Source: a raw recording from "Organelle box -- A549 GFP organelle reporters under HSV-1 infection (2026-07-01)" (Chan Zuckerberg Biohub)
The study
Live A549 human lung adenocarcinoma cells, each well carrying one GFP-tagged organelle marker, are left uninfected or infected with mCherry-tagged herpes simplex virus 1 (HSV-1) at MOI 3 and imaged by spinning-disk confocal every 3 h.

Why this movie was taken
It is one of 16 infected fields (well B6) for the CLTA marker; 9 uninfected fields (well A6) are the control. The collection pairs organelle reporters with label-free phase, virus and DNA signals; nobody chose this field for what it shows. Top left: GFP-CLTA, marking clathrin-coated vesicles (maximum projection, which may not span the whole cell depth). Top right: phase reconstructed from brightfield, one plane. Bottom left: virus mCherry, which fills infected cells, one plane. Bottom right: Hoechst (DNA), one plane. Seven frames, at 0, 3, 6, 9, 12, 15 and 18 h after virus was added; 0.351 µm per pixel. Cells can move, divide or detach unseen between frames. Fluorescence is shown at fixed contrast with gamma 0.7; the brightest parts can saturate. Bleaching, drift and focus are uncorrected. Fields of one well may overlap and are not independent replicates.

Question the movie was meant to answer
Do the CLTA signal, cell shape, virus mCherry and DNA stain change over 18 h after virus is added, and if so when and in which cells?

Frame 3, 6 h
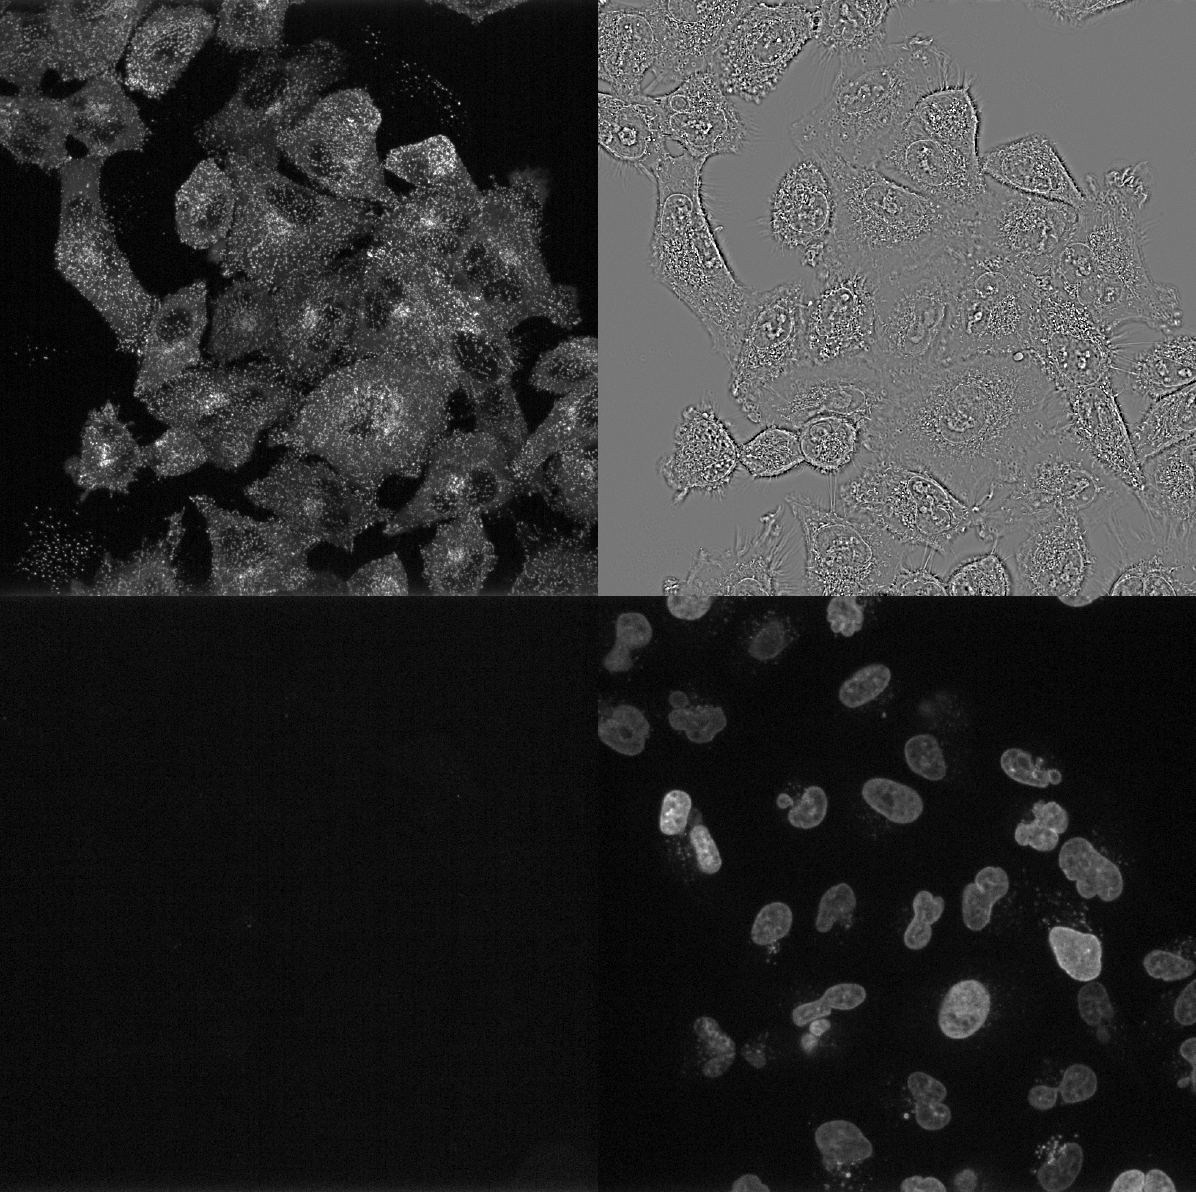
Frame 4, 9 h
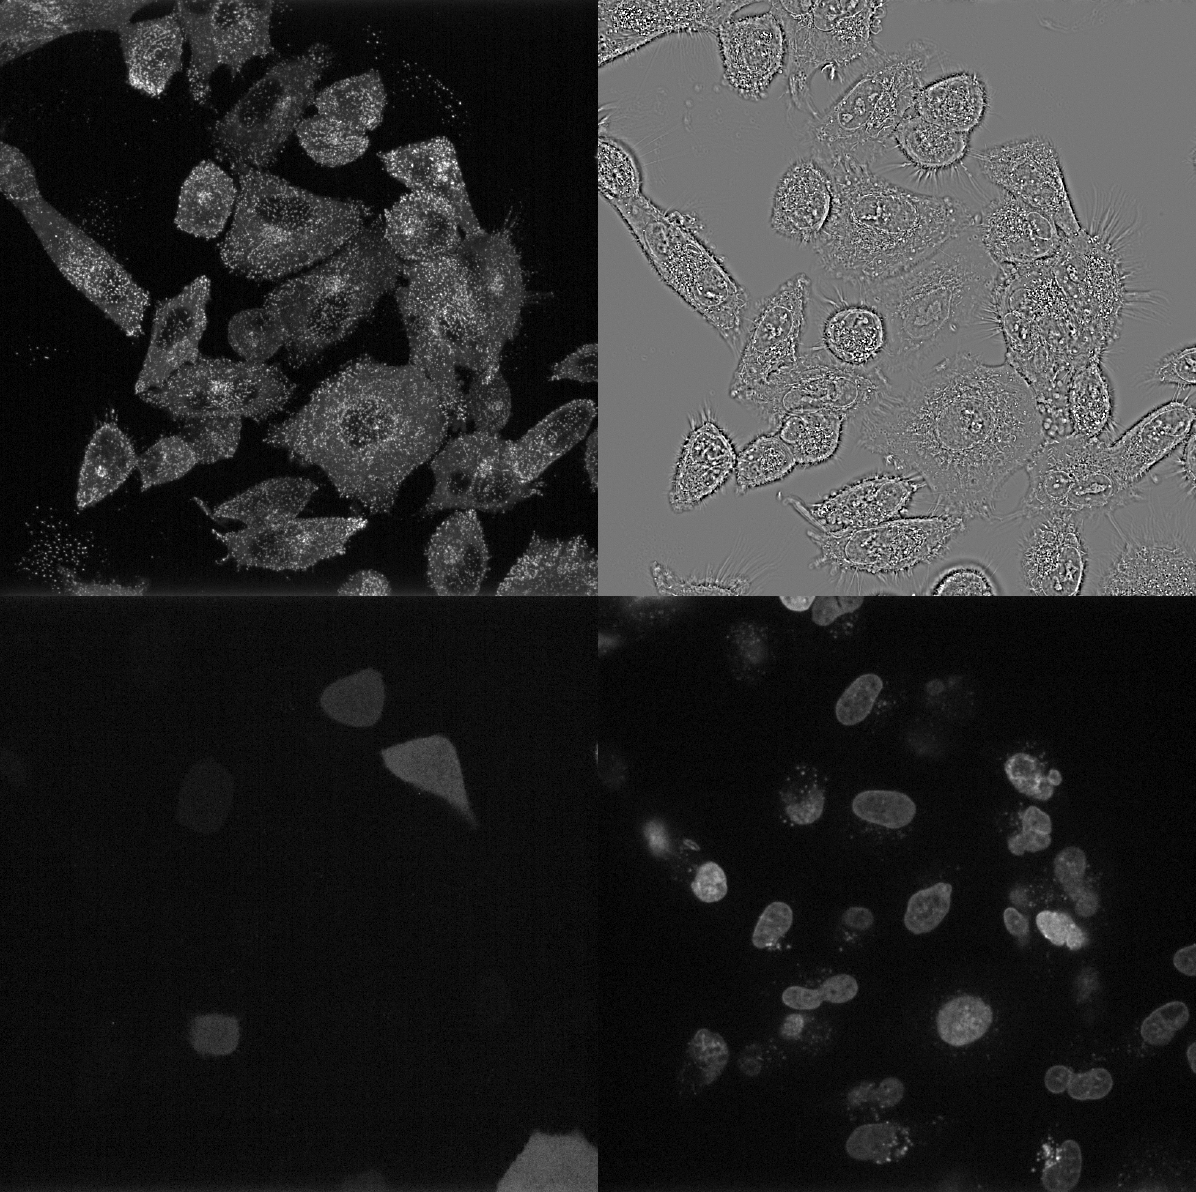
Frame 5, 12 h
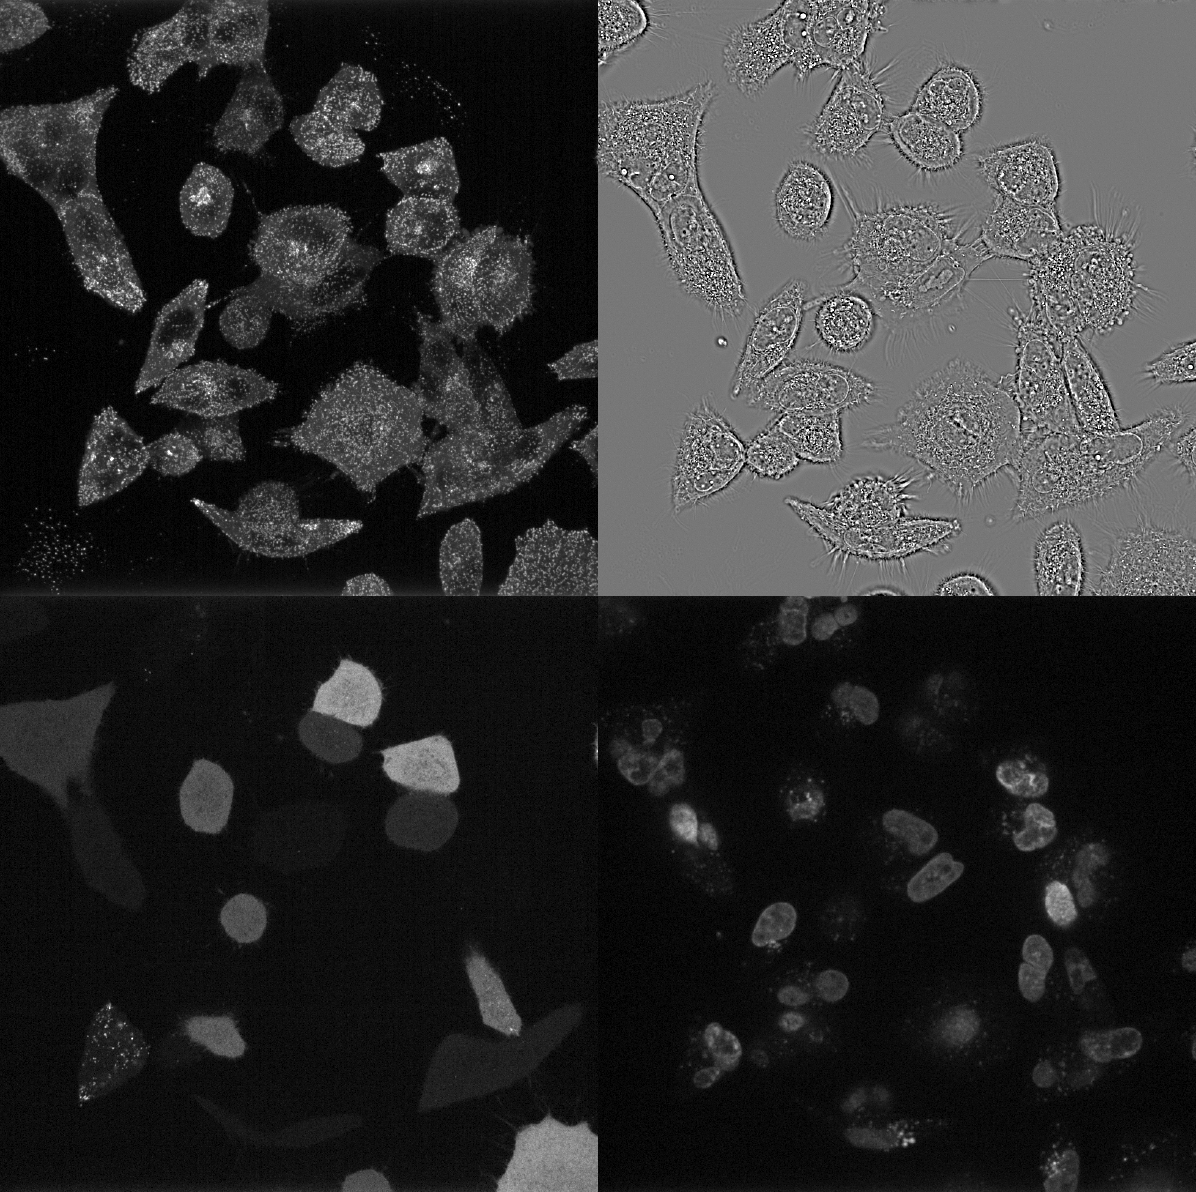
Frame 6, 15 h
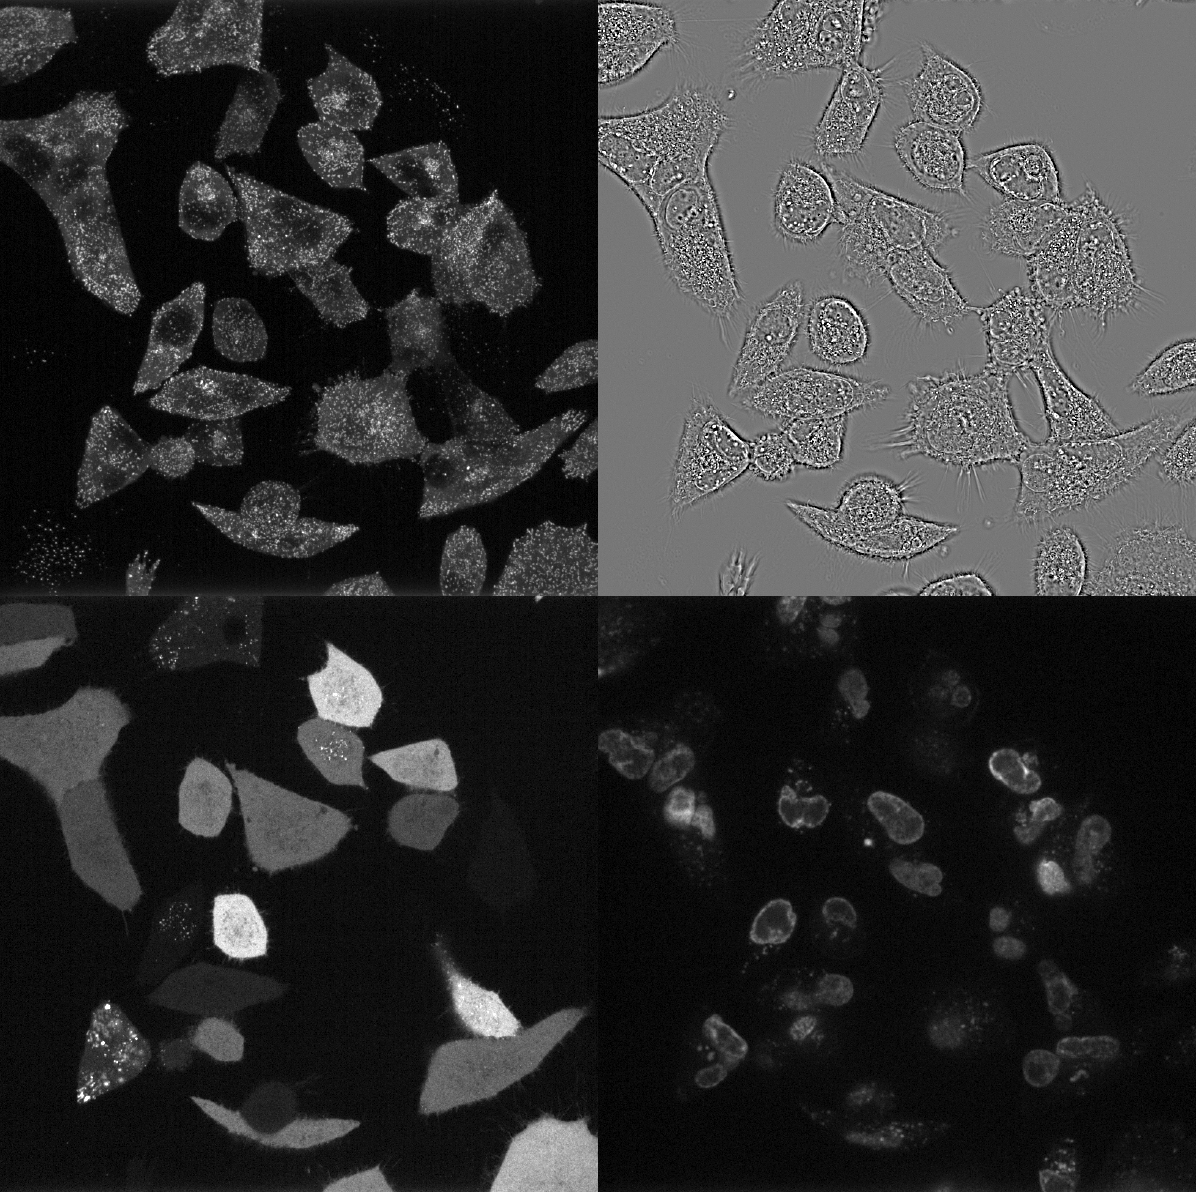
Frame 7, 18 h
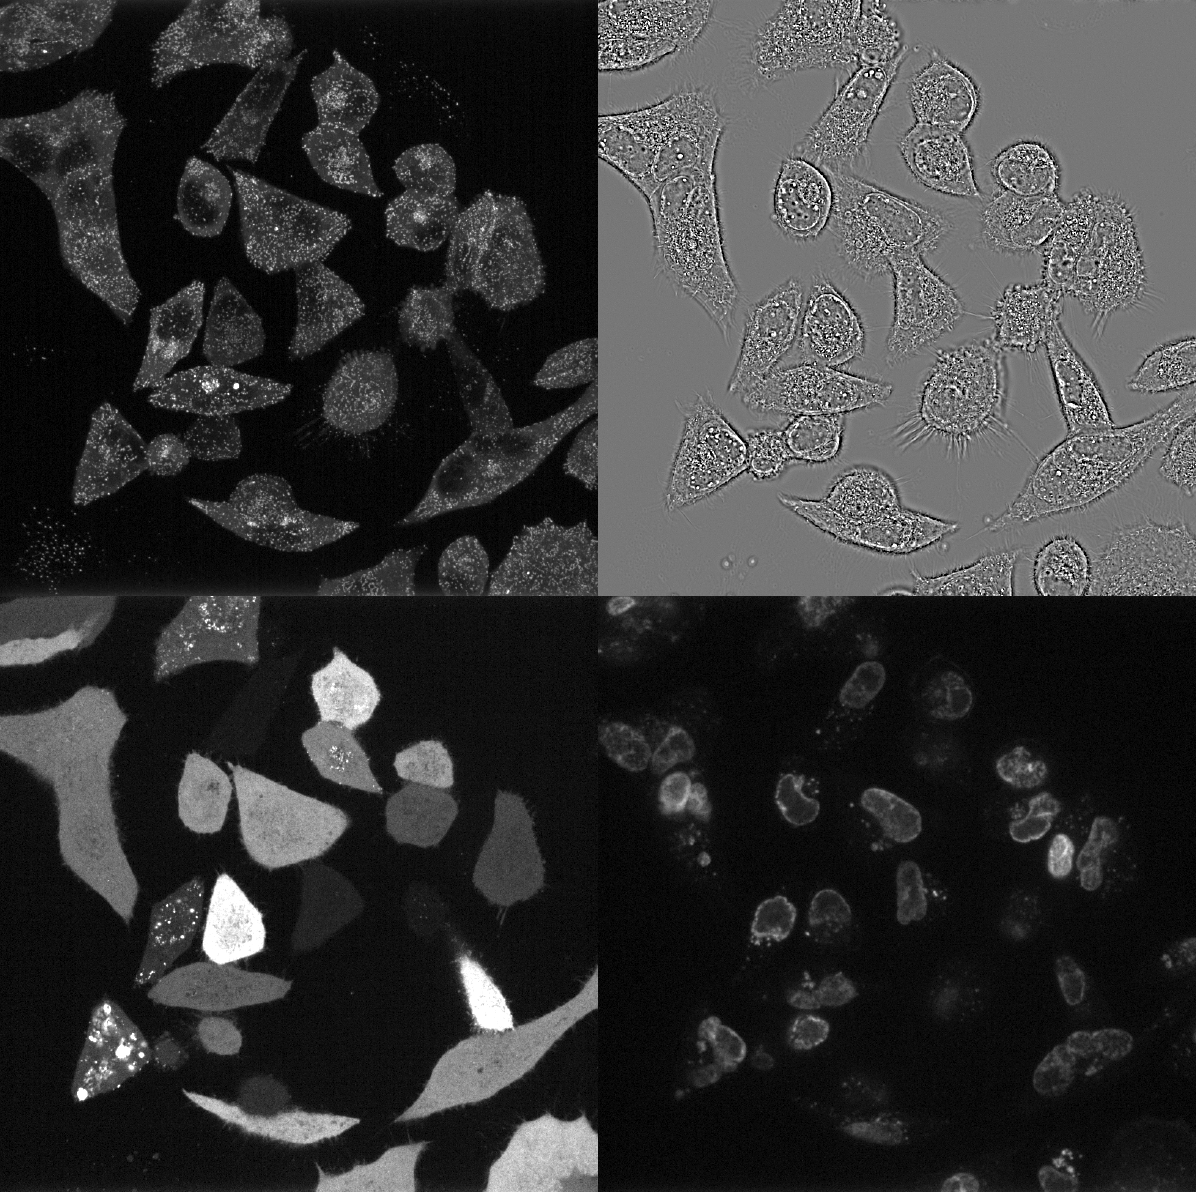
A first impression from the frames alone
A minority of cells show punctate mCherry with little diffuse mCherry, and the bodies grow. Seen: these cells carry bright mCherry specks on a dim diffuse background, whereas most positive cells are evenly filled. In the lower-left cell the specks are present at 12 h and are larger and brighter by 18 h; in the spindle cell they first lie over the nucleus and later spread to the tip. Known: a soluble reporter should fill a cell, and mCherry survives lysosomal acid well. Inference: these cells may follow a different course, such as degrading or sequestering mCherry, taking up debris or virions from neighbours, or concentrating a virion-associated form of the reporter. Bodies that appear before or without strong diffuse signal fit uptake or restricted infection better than simple high expression. The spindle cell has rimmed chromatin despite weak diffuse signal, so at least that cell appears to be infected.

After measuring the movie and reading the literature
Some infected cells gather viral mCherry into specks
In one well of herpes-infected lung cells, about one in six cell regions (15 of 96 at 18 h) holds the virus's red reporter in bright specks; in three followed cells the specks grew or multiplied, and in a few cells they lay mainly within the outline of the nucleus, but what they are is untested.

First, what is untested. Nothing here identifies the specks: there is no lysosome, capsid or autophagy marker, no z-stack of mCherry and no donor-labelled culture, and distance to bright neighbours was not measured.

What is seen is real. Most infected cells fill evenly with viral mCherry, while 15 of 96 segmented regions at 18 h carry bright specks. Two uninfected fields never show more than two modest spots per frame. Specks recur clearly in two of three other infected fields and weakly in B_6_14. All are one well.

In the three named cells the larger specks grow and, in the spindle and top cells, number nearly doubles; in the triangle number falls at the end as bodies enlarge, and median size never changes. The mCherry image is a single plane, so projection did not create the specks; only GFP is projected. Fixed contrast, resizing and saturation distort the largest sizes, and 3-h sampling can miss the true first appearance. Specks pasted into evenly filled cells are recovered at 44-52% in a dim cell but only 7-19% in a saturated one. The minority is thus not only masking, but bright cells cannot be scored.

The low diffuse signal is not a stable trait. It rises with the specks in all three named cells, and punctate cells are only marginally dimmer as a class (p=0.57, 0.047, 0.07 at 12, 15, 18 h).

The first reader favoured uptake or restricted infection. I lean, at about 55%, toward the cell's own product. Specks appear when mCherry comes on, and the spindle and two B_6_7 cells have the rimmed nuclei of infection. In those three of twelve cells specks are over-represented within the Hoechst outline after correction for 20 tests (spindle 28 of 37 against 38% of area); in two, the spindle and one B_6_7 cell, they lie there first and elsewhere one frame later. Eight of twelve cells, including the triangle, show no enrichment, a rounded cell is borderline with blurred Hoechst, and bodies lying above the nucleus cannot be excluded. One B_6_4 cell has specks while its diffuse signal stays flat and very low, which favours uptake there. Several kinds of body may be mixed.

GFP and Hoechst overlap is unconvincing, which does not exclude lysosomes, where red fluorescent proteins persist. Nuclear aggregates are known for VP26-tagged HSV-1, but the archive does not name this construct. I claim a repeatable heterogeneity within one well, a new case of known kinds of body, with modest interest. Knowing the construct, z-stacks and a mixed-culture test would decide.

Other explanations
Uptake of debris or virions from neighbours (about 25%): for, a B_6_4 cell with specks and flat, very low diffuse signal and specky cells touching bright ones. Against, rimmed nuclei and nuclear-outline enrichment in a few cells. Neighbour distance was not tested.
Two or more kinds of body, some self-made and some taken up (about 15%): fits the mixed nuclear and non-nuclear cells.
Autofluorescence or inoculum particles (about 3%): faint granules occur in one B_6_4 cell at 0-6 h (99.9th percentile 0.10-0.13 linear) and fade, and dots occur in controls at 0 h; control spots above 0.05 never exceed 2 per frame.
Bleed-through from GFP-CLTA or clathrin vesicles (about 2%): best-offset z 0.0-2.7 for GFP and -0.3 to 1.8 for Hoechst. Three of the 15 GFP values reach 2.5-2.7, but each is the best of 25 offsets. A weak association in those cells is not excluded.
Masking as the whole explanation (not supported, but it limits the count): pasted residual specks were recovered at 44-52% in one evenly filled cell of brightness 0.13, 23-35% at 0.30, 16-29% at 0.41, 12-26% at 0.5 and 7-19% net in a saturated cell (one cell per level). Dim evenly filled cells would show such specks; bright cells could hide most, so the true fraction may be higher.

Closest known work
Nearest, opened by keyword only: PMC3432071, HSV-1 with fluorescently tagged VP26 forms nuclear fluorescent aggregates depending on tag, cell type and progression of infection, often without capsids. Same: nuclear fluorescent bodies in infected cells. Differs: a known capsid fusion in other cells; here the tag is unknown, most A549 cells are evenly filled, and only 3 of 12 cells show nuclear enrichment. Left as new: the mixture of even and specky cells in one culture, with timing.
PMC9385206 (opened by keyword): red fluorescent protein resists proteolysis and accumulates in lysosomes; no infection. It could explain the cytoplasmic bodies.
PMC3416809 (opened by keyword): virions and cytoplasm in autophagosome-like vesicles of HSV-1-resistant gro29 mouse cells.
PMC6570482 (opened by keyword): cell-to-cell variability and abortive HSV-1 infection; no punctate reporter in the passages read.
PMC2752995 (not opened, abstract only): nuclear VICE quality-control domains at 2-3 h; earlier than these specks.

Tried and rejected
Whole-field spot counts: include filopodia and cell edges in infected fields (136-400 above 0.1 at 18 h, even in B_6_14 with few specky cells), so they show only that controls are clean, not how many specks exist. Thresholded body areas merge in bright cells; replaced by LoG blobs, whose largest values are unreliable. Colocalisation against shifted positions: no convincing peak. The nuclear mask failed on the autofluorescent B_6_4 cell, so the intended control for nuclear exclusion is missing. One nuclear/cytoplasmic diffuse ratio (3.03) came from a merged neighbour and was discarded. Separating punctate cells by low diffuse signal failed. Neighbour-distance test: not run.

